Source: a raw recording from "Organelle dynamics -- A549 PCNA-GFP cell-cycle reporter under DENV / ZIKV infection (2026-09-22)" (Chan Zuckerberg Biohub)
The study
Live A549 human lung adenocarcinoma cells, endogenously tagged with PCNA-GFP, were left uninfected or infected with Dengue or Zika virus at MOI 5 (70,000 cells seeded per well) and imaged in 3D on the mantis label-free and light-sheet microscope. With this marker, 28 fields were filmed per condition, one well each.

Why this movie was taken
It is one of the uninfected control fields (well C2), for comparison with the Dengue (C3) and Zika (C4) wells; it was not chosen for any event. Left: PCNA-GFP fluorescence (white), a reporter of S-phase DNA replication foci. Right: label-free phase of the same field, one plane. There are 91 frames, 30 min apart, from 3 to 48 h after the other wells were infected; no virus was added here. Scale 0.227 µm per pixel. The fluorescence is a projection that may not span the full cell depth, reduced in size, shown at gamma 0.55 with fixed contrast; the brightest parts can saturate. Bleaching, drift and focus are uncorrected. Predicted nucleus and membrane channels are not shown. Fields of one well may overlap, so they are not independent replicates.

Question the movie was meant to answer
How do the PCNA signal and the shape, number and arrangement of uninfected cells behave over about 45 h?

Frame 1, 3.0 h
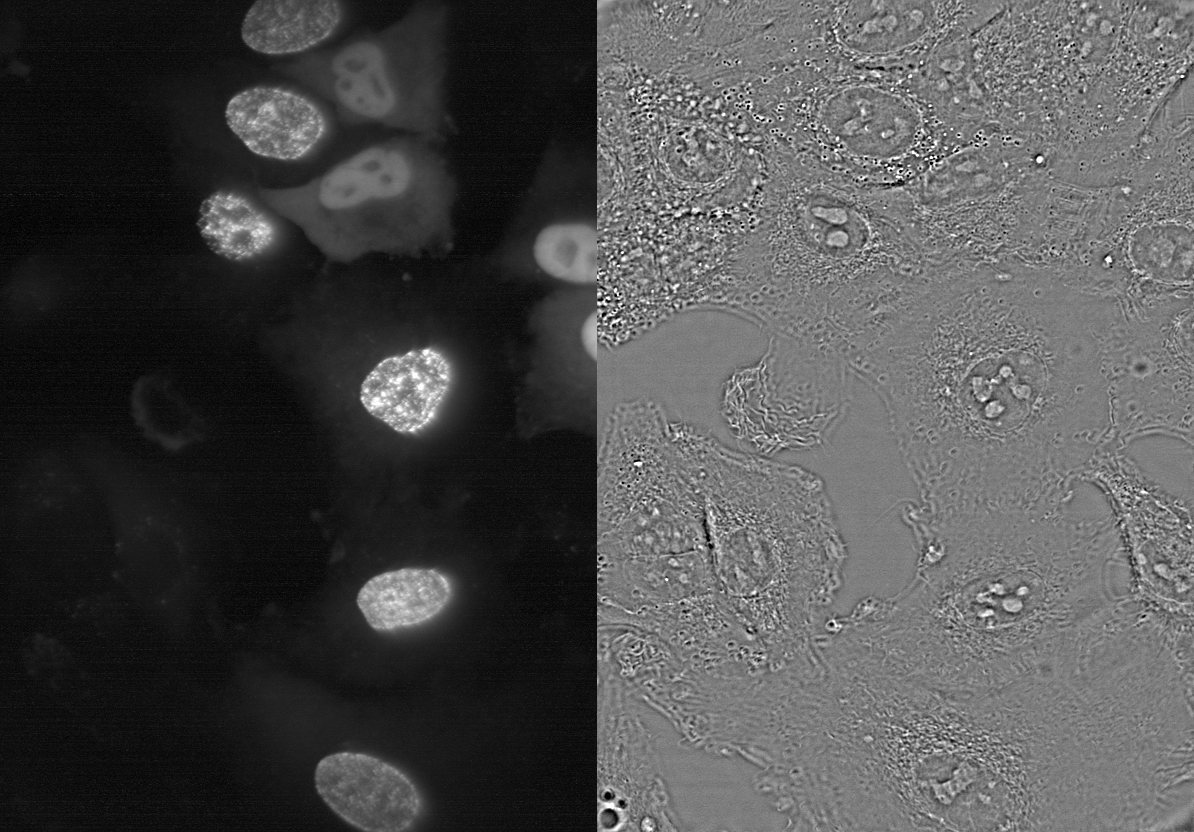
These A549 cells are lung epithelial tumour cells that spread as a flat sheet and divide without synchrony. PCNA is the sliding clamp that encircles DNA and holds polymerases and repair factors at the fork. In S phase it gathers into replication foci; outside S phase it is mostly diffuse in the nucleoplasm and excluded from nucleoli. In other mammalian cells, foci progress from many fine interior points in early S, through sites lining the nuclear and nucleolar edges, to fewer, coarser sites as late-replicating heterochromatin is copied. This uninfected field sets the baseline of cycling, movement and crowding against which Dengue and Zika effects can be judged.

The population is already mixed in cycle stage. About six nuclei carry foci and so are probably replicating. The two lowest and the uppermost are fine-textured with a bright rim at the nuclear edge, which suggests mid S; the bright central nucleus has large clusters, suggesting later S; the one up and to its left has interior foci and dark nucleoli without a rim, closer to an early pattern. One frame cannot settle these stages. Several neighbours show smooth nuclear PCNA with dark nucleoli and a visible cytoplasmic pool, consistent with G1 or G2, which one frame cannot separate. Cells left of the gap have nuclei in phase but almost no PCNA signal, perhaps from low expression or incomplete tagging. The sheet is not confluent: thin lamellae border bare substrate, leaving room to migrate and divide. No cell is clearly in mitosis.

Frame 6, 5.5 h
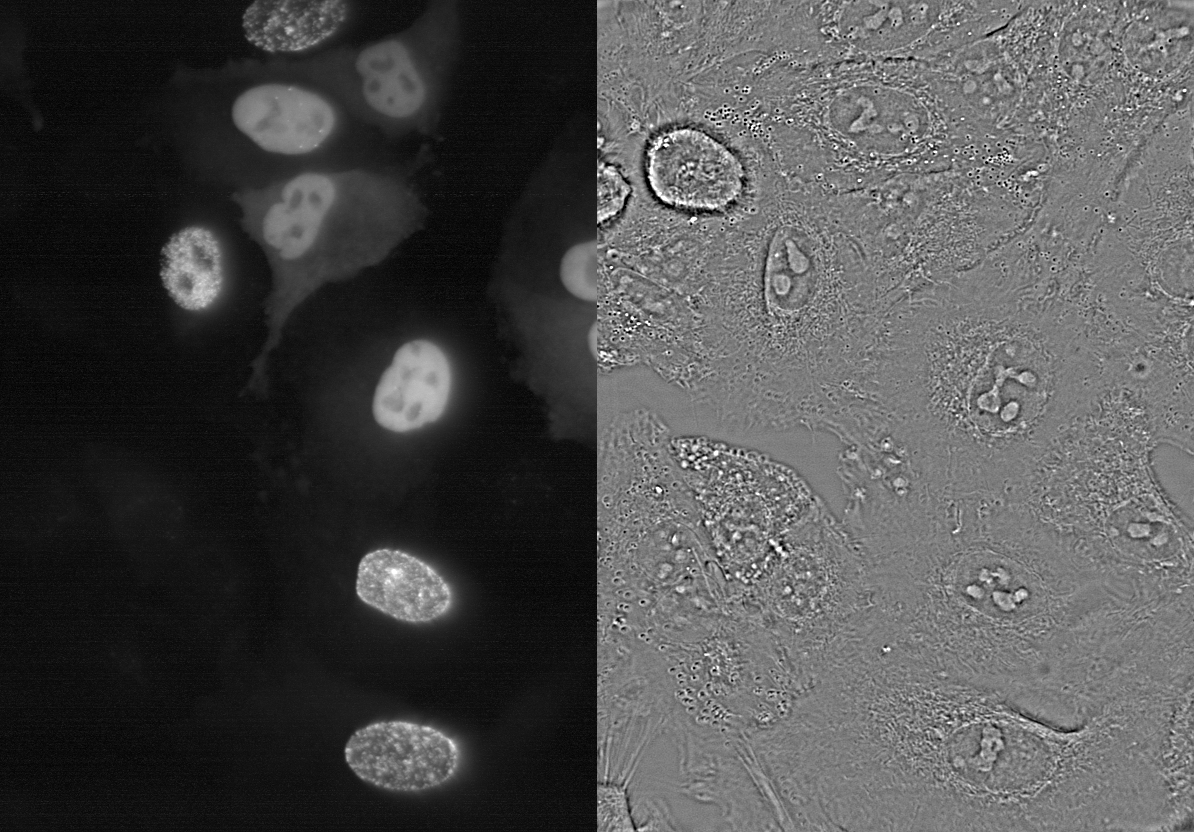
Two cells finished replicating their DNA and probably entered G2. PCNA in the bright central nucleus condensed into fewer, rounder foci by 4.5 h, a late-S pattern, then was diffuse with dark nucleoli by 5.0 h. The nucleus second from the top followed by 5.5 h, keeping only a few spots. In other cells the clamp is unloaded by ATAD5-RFC as forks finish; here neighbours keep sharp foci, so defocus is unlikely. Both nuclei stay bright with little cytoplasmic PCNA, so the dimmer neighbours with a cytoplasmic pool may be in G1. The uppermost and two lowest nuclei show more distinct foci, consistent with progress through S.

Left of the gap, a PCNA-dim cell rounded on retraction fibres at 4.0 h, split into blebbing daughters by 4.5 h and then respread. A second dim cell has now rounded, probably for mitosis. Weak signal therefore does not mean arrest, which favours poor tagging or low expression. Spreading lamellae have narrowed the gap.

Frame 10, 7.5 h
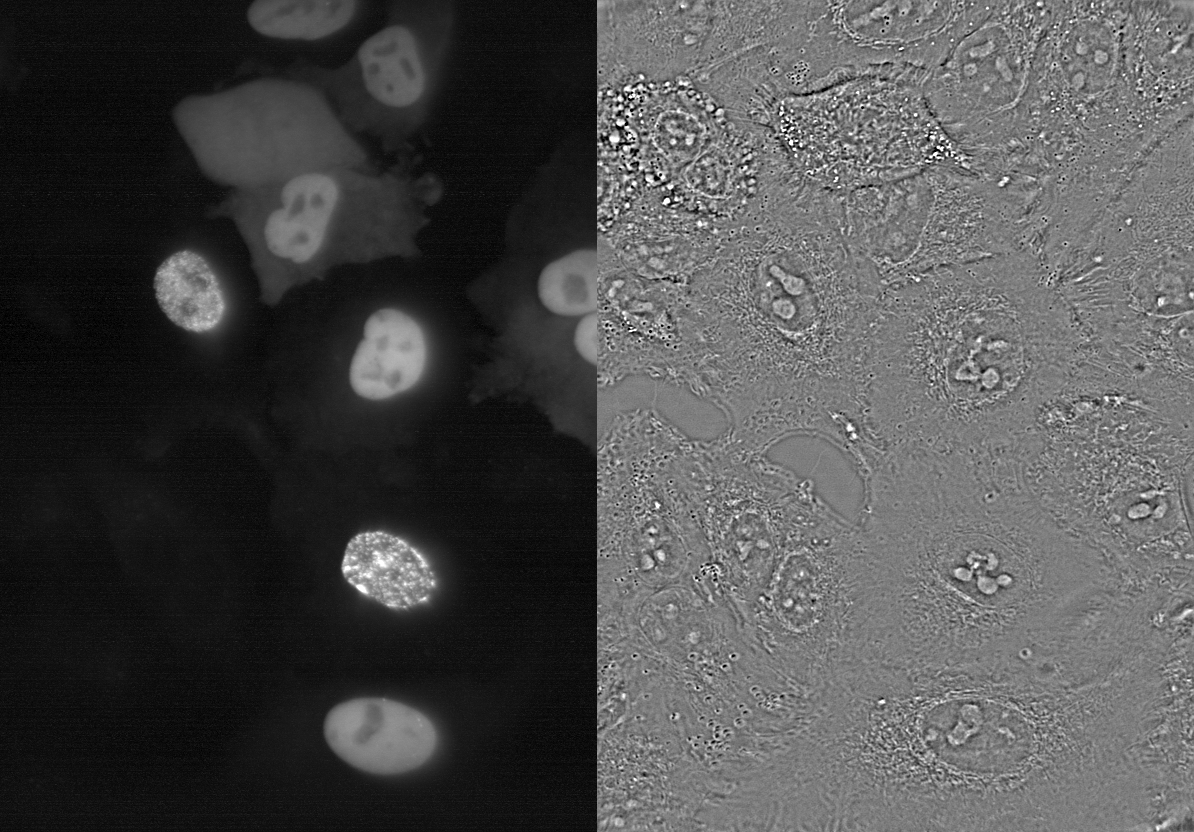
The cell second from the top has entered mitosis, supporting the earlier G2 call. PCNA was still confined to its nucleus at 7.0 h but fills the whole cell by 7.5 h, as the nucleus and nucleoli vanish in phase and the cell draws in its edges. Nuclear envelope breakdown best explains this, putting G2 at roughly 2 h. The central cell finished S slightly earlier yet remains intact, so G2 length varies.

The uppermost and lowest nuclei also finished replicating. Foci in the lowest thinned into sparse, bright late-S sites by 6.5 h, and both nuclei were diffuse by 7.0 h. The nucleus just above the lowest is coarsening, with bright peripheral patches, probably late-replicating heterochromatin. The left nucleus still replicates, its many interior foci little changed, as expected well before the end of S.

The rounded PCNA-dim cell divided by 6.0 h; its daughters have re-formed nucleoli, though a fringe of blebs still borders them. Advancing lamellae have split the gap into two small openings.

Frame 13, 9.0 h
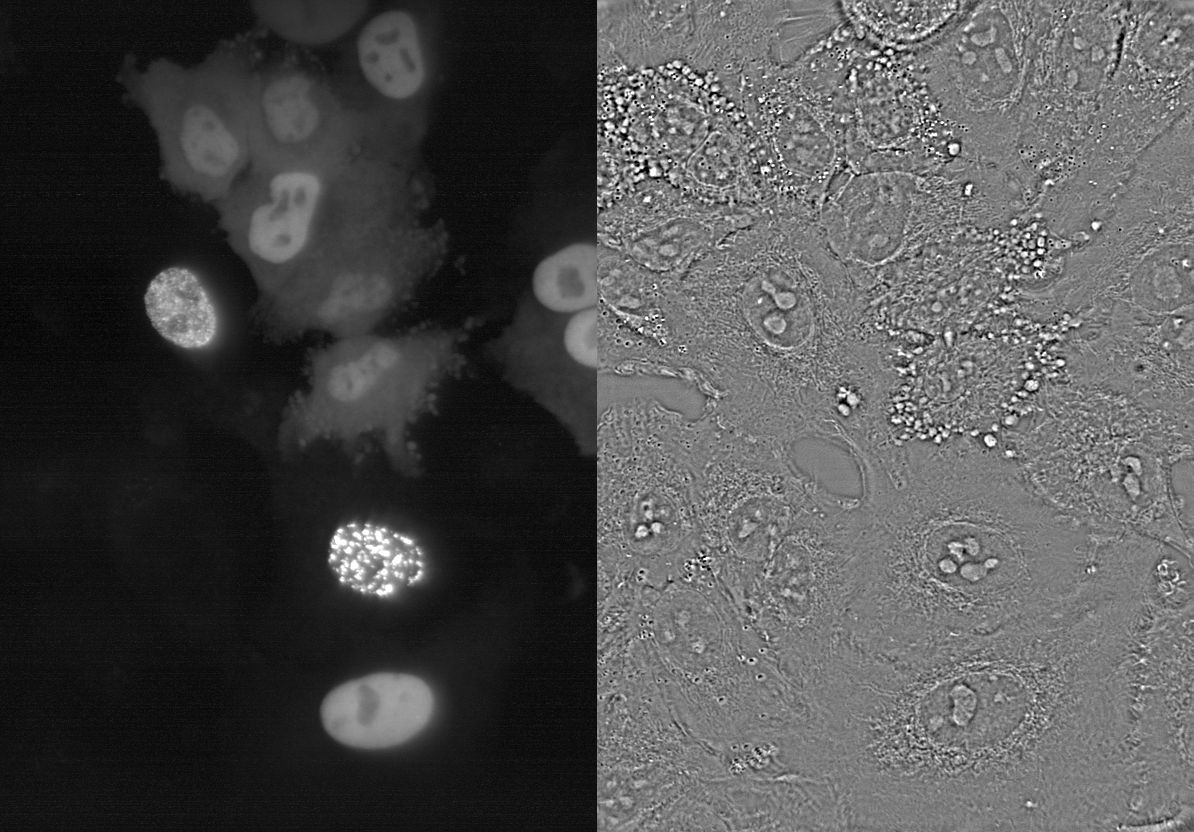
Three PCNA-bright cells that finished S phase one after another are now dividing in turn. The cell second from the top cleaved by 8.0 h. The central cell broke down its nuclear envelope by 8.0 h, releasing PCNA throughout a body held by retraction fibres, and was two blebbing daughters by 8.5 h. Its G2 therefore lasted about 3 h. The uppermost cell has now rounded with diffuse PCNA, after roughly 2 h in G2, while the lowest remains in interphase, probably G2.

In the central cell's daughters, dark bars at 8.5 h fit compact chromosomes that exclude PCNA. By 9.0 h the daughters are respreading and PCNA is refilling their nuclei, consistent with rebuilt envelopes and renewed import. Both new pairs keep a cytoplasmic pool, which supports reading similar neighbours as G1.

The nucleus above the lowest has coarsened into large, bright foci, consistent with later S, while the left nucleus keeps finer foci. The gap's remaining openings are still shrinking.

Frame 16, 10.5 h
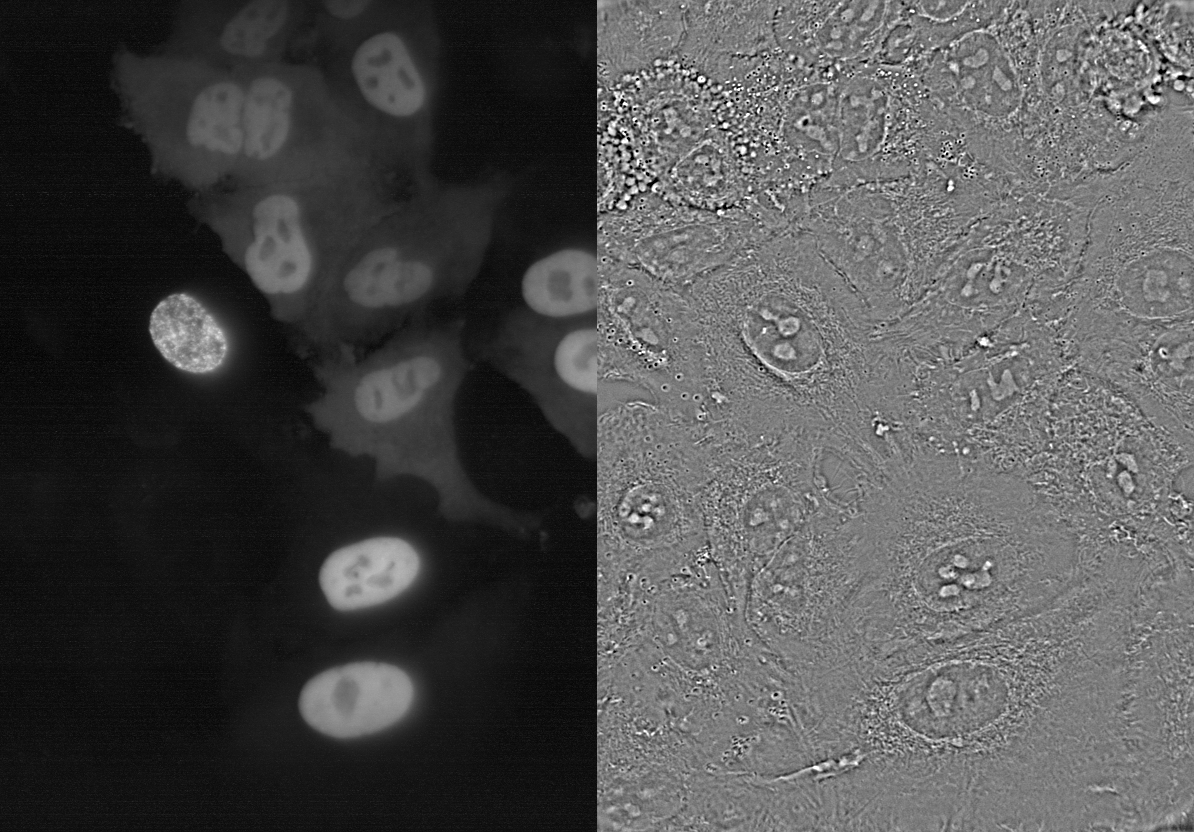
The nucleus just above the lowest has finished S phase. At 9.0 h its PCNA was still packed into large foci, but by 9.5 h it was smooth apart from nucleolar gaps, so the last clamps were released, or nearly so, within one 30-min step. It has probably entered G2. The lowest cell has stayed in apparent G2 for about 3.5 h, longer than the three that divided, while the left nucleus keeps its foci, implying at least 7.5 h of replication.

The uppermost cell is no longer rounded, and two dim nuclei lie near its site by 9.5 h, with blebs between them and the cell below; they are probably its daughters. The central cell's daughters have lost their blebs and spread, the lower one extending a long process, and nucleoli are distinct again, as expected in early G1. The nuclei of the other new pair have moved together. A cleft separated the two cells at 9.0 h but no border shows now, so separate daughters are likelier, although furrow regression is not excluded.

Lamellae have closed most of the gap. A PCNA-dim cell at the upper right went from spindle-shaped to rounded and blebbing: mitosis, detachment or death remain possible.

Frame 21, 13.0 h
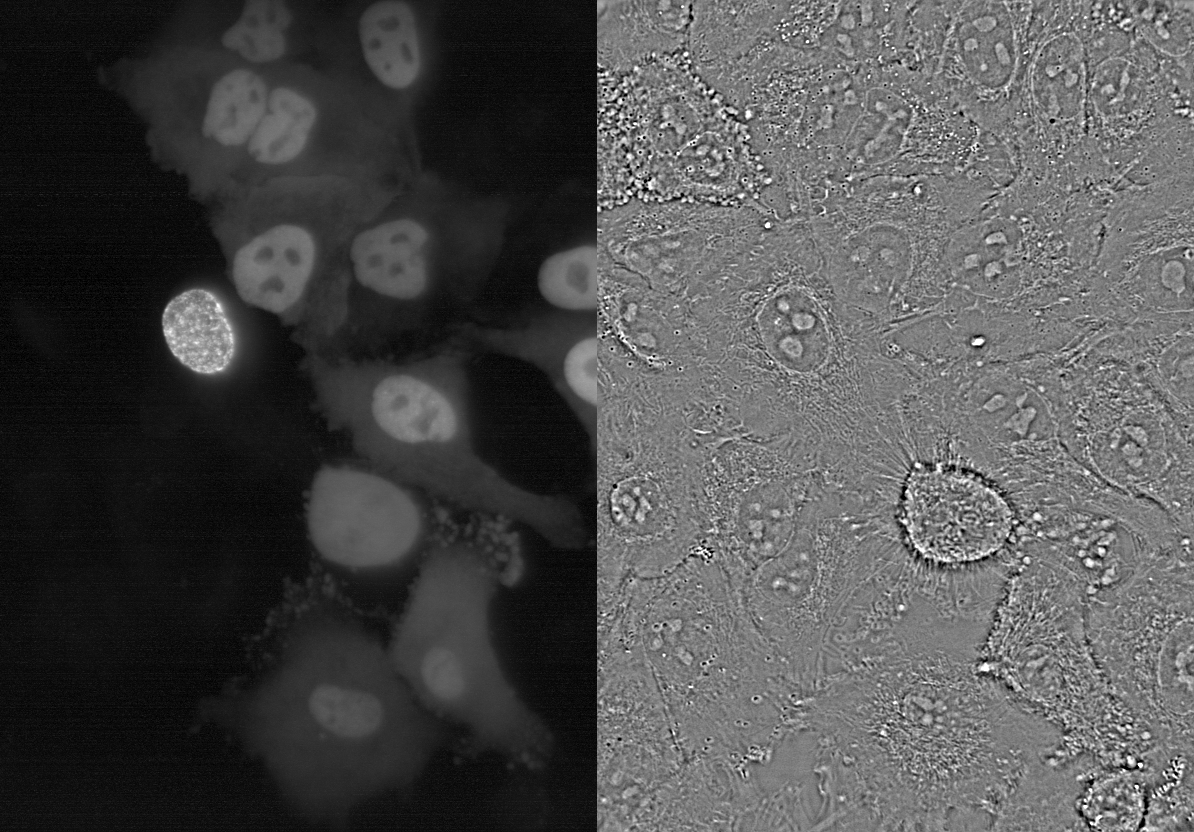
The last two bright cells in apparent G2 entered mitosis one after the other. The lowest kept PCNA in its nucleus until 11.5 h. By 12.0 h the clamp filled a rounded body on retraction fibres, consistent with nuclear envelope breakdown, and by 12.5 h there were two blebbing daughters. At 13.0 h they are respreading and PCNA is concentrating in small nuclei, probably through renewed import, while most stays cytoplasmic. Its neighbour above lost its nuclear boundary between 12.5 and 13.0 h and is now rounded. G2 therefore lasted about 5 h and 3.5 h, against 2 to 3 h in earlier dividers.

The left nucleus still replicates after at least 10 h, its foci now brighter and more separate, suggesting progress through S. The central cell's daughters show no clear foci about 4.5 h after cleavage, consistent with G1.

The blebbing PCNA-dim cell at the upper right flattened by 11.5 h with an intact nucleus, arguing against death and favouring mitosis. At the lower right edge, blebs at 12.0 h gave way by 12.5 h to two dim bodies pressed together along a sharp cleft, probably newly divided daughters, although the parent's rounding was not clearly in view.

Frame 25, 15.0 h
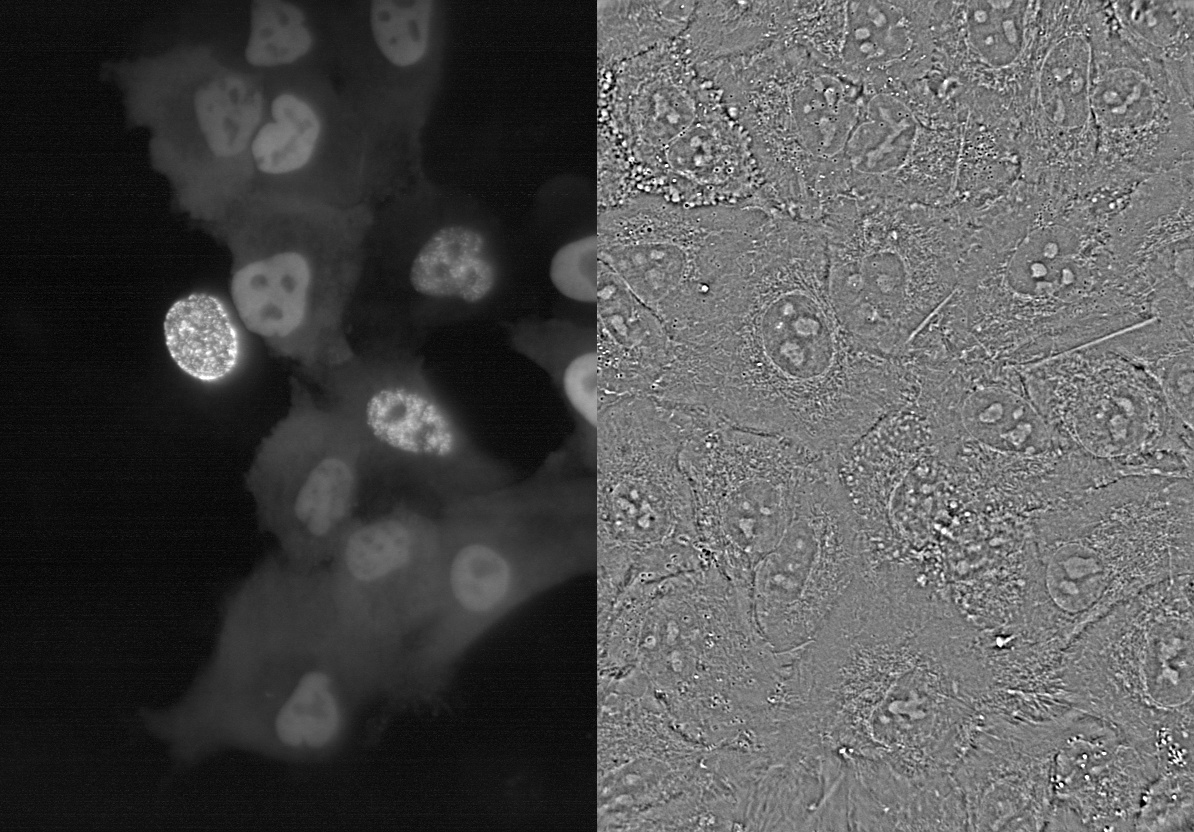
Both daughters of the central cell have gone from mitosis into DNA replication. The lower daughter, recognisable by its long process, was nearly smooth at 13.0 h, mottled by 13.5 h and full of distinct PCNA foci by 14.0 h. This fits clamp loading at newly fired origins and puts its G1 near 5 to 5.5 h, supporting the earlier G1 call. Its sister, the nucleus up and to its right that has stayed in view since cleavage, was mottled by 14.0 h with distinct foci by 14.5 h as its cytoplasmic pool faded. The sisters therefore entered S about half an hour apart. Repair foci are less likely, given how densely they fill both nuclei.

The rounded cell aligned its chromosomes by 13.5 h, seen as a dark bar excluding PCNA, and cleaved by 14.0 h. Its blebbing daughters regained nuclear PCNA by 14.5 h and are respreading.

The left nucleus still replicates after at least 12 h, its foci brighter. The lowest cell's daughters have separated and spread broadly, with larger nuclei. The two dim bodies at the lower right have flattened into neighbours that still share a border, which supports division over death.

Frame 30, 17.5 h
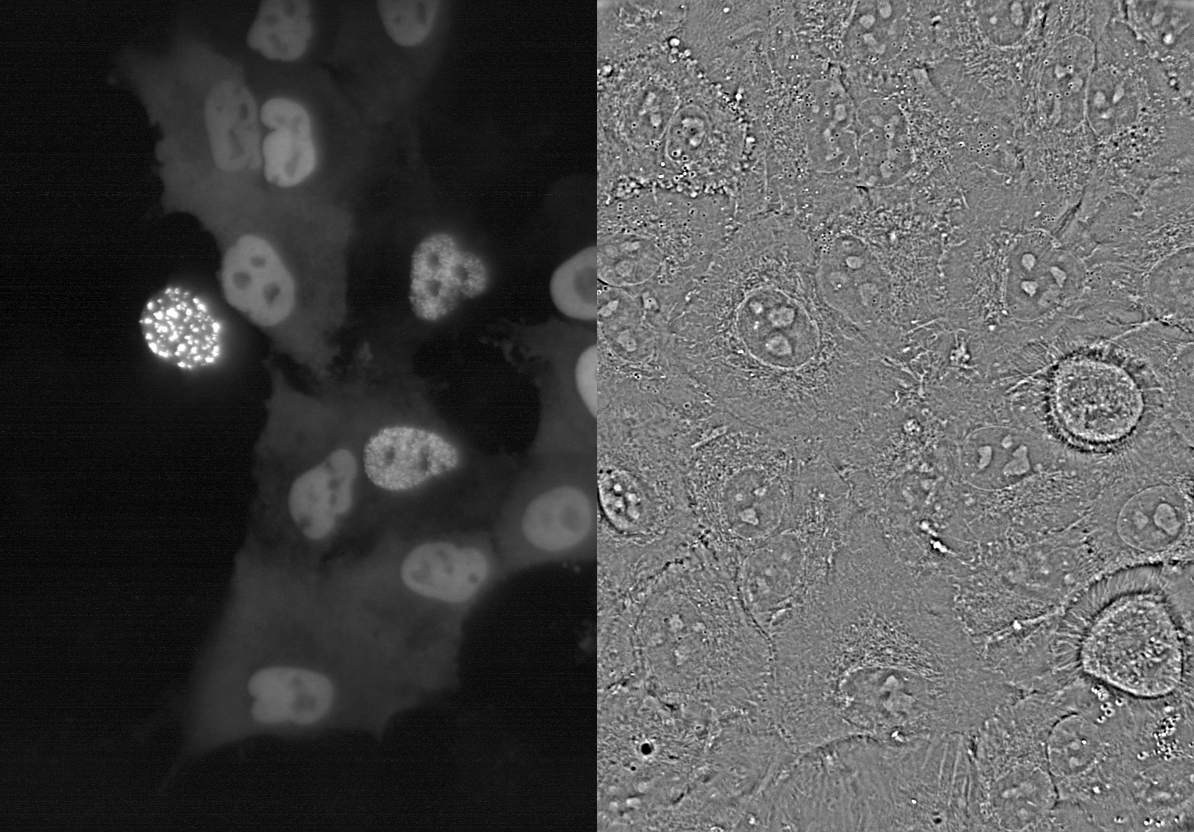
The left nucleus has reached a late-S pattern. Its PCNA was still spread over many crowded sites at 16.0 h, then gathered by 17.0-17.5 h into fewer, larger, well-separated foci, probably clusters of forks in late-replicating heterochromatin. It has replicated for at least 14.5 h; this orderly coarsening favours slow progress over a stalled S phase. The central cell's lower daughter and its probable sister instead carry finer, more even foci, and the lower daughter's nucleus has become rounder and fuller, consistent with early S as more origins are engaged.

The four lower nuclei stay diffuse with a cytoplasmic PCNA pool, consistent with G1, including the lowest cell's daughters about 5 h after cleavage. The granular bodies of the newest daughters have flattened.

Two PCNA-dim cells at the right rounded between 17.0 and 17.5 h, leaving radial retraction fibres. The upper one's nucleoli had already faded by 17.0 h, supporting mitotic entry; the lower is probably also mitotic, but neither has divided yet.

